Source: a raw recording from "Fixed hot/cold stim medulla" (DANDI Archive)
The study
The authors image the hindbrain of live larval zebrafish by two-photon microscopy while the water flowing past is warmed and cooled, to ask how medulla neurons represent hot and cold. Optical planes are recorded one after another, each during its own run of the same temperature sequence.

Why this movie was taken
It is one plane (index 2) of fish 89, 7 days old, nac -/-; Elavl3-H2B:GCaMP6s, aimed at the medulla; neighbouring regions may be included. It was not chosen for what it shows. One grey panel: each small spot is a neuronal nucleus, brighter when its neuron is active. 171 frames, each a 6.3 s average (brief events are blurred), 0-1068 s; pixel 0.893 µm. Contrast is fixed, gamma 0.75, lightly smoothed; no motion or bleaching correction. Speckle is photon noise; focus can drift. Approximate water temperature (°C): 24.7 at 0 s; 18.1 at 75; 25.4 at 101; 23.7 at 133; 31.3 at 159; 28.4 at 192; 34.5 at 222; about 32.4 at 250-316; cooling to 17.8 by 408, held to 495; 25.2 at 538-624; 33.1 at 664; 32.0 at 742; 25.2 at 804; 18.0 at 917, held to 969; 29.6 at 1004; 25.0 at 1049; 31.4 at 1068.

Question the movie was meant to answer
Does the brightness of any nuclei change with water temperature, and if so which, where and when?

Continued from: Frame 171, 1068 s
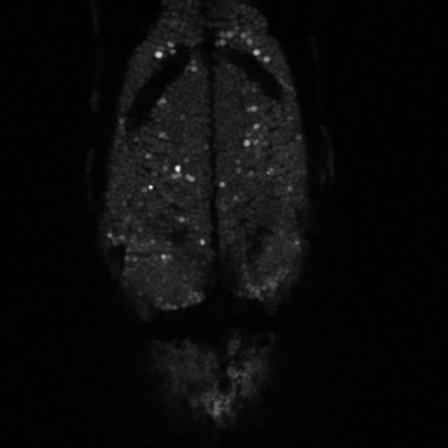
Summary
Zebrafish hindbrain neurons probably receive skin temperature signals through trigeminal and other somatosensory pathways, as known from other work. Nuclear GCaMP6s reports their firing with a lag of seconds. Cooling recruited granule-like neurons at the rostral end (possibly cerebellar; position does not settle it) and medullary cells at 38-82, 346-421 and 867-930 s. Different granule-like cells answered different coolings: a dense lateral group in one half rose in all three, whereas a chain along the edge of the other half rose only in the long cooling from 32 °C. During the cold holds, many cells faded while a few paramedian medullary neurons rose later (421-465 and 930-974 s); rewarming dimmed both. Warmth favoured a rostral paramedian group and, when prolonged, caudolateral clusters. The paramedian group also brightened with brief medullary bursts (295, 333 and 653 s), so it may follow movement or arousal. At 999 s, more than half of the medullary nuclei fired nearly together, then went quiet within about 12 s. Depth shifts repeatedly changed which cells were sampled.

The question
Yes for cold, doubtfully for heat. Of about 430 nuclei, 45 were at least 1.5 times brighter in all three coolings than in warm or 25 °C frames at roughly similar depth: 29 in the medulla and 16 in the dense granule-like group of one half. Only 5 passed a comparable test for 25 °C, and 3 for heat. They peaked near 18 °C, partly declined during the cold holds, and dimmed on rewarming (88-107, 515-521 and 980-986 s), so they weight cooling or adapt. Another 45, including the edge chain, responded only in the cooling from 32 °C, so thermal history matters. The rostral paramedian group (157-163 and 647-829 s) and caudolateral clusters (308-383 and 660-829 s) are weaker warm candidates, because they stay active into cooling. One fish, few repeats, depth drift and unrecorded behaviour prevent firm tuning.

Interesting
1. A medulla-wide volley struck at 999 s during fast rewarming from cold, but similar warming at 1055-1068 s evoked none. Broad bursts also appeared at 993-999 s in three other runs of this fish, but not in two other fish, so fast rewarming from cold probably provokes it in this individual, perhaps as struggling or escape. I am confident that it was neuronal and tied to the stimulus, but unsure of its cause. Tail recording, paralysis with motor-nerve recording, and ramps from different starting temperatures would test this.

2. The edge chain was about six times brighter near 18 °C in the cooling from 32 °C than in either cooling that started near 24-25 °C, at the same depth, and a separate run of this fish showed the same preference. These cells may encode the size of the drop from an adapted warm state. Confidence is fairly high for the difference and low for the mechanism; equal drops from different adapting temperatures would decide.

3. The stronger granule-like side switched: one half led in the first and third coolings, whereas the chain side was brighter, but faded sooner, in the second. Lateralised circuits, a tilted brain that exposes different layers, or uneven flow could explain this. My confidence is low. Reversing the flow, levelling the brain, and comparing many fish would separate these.

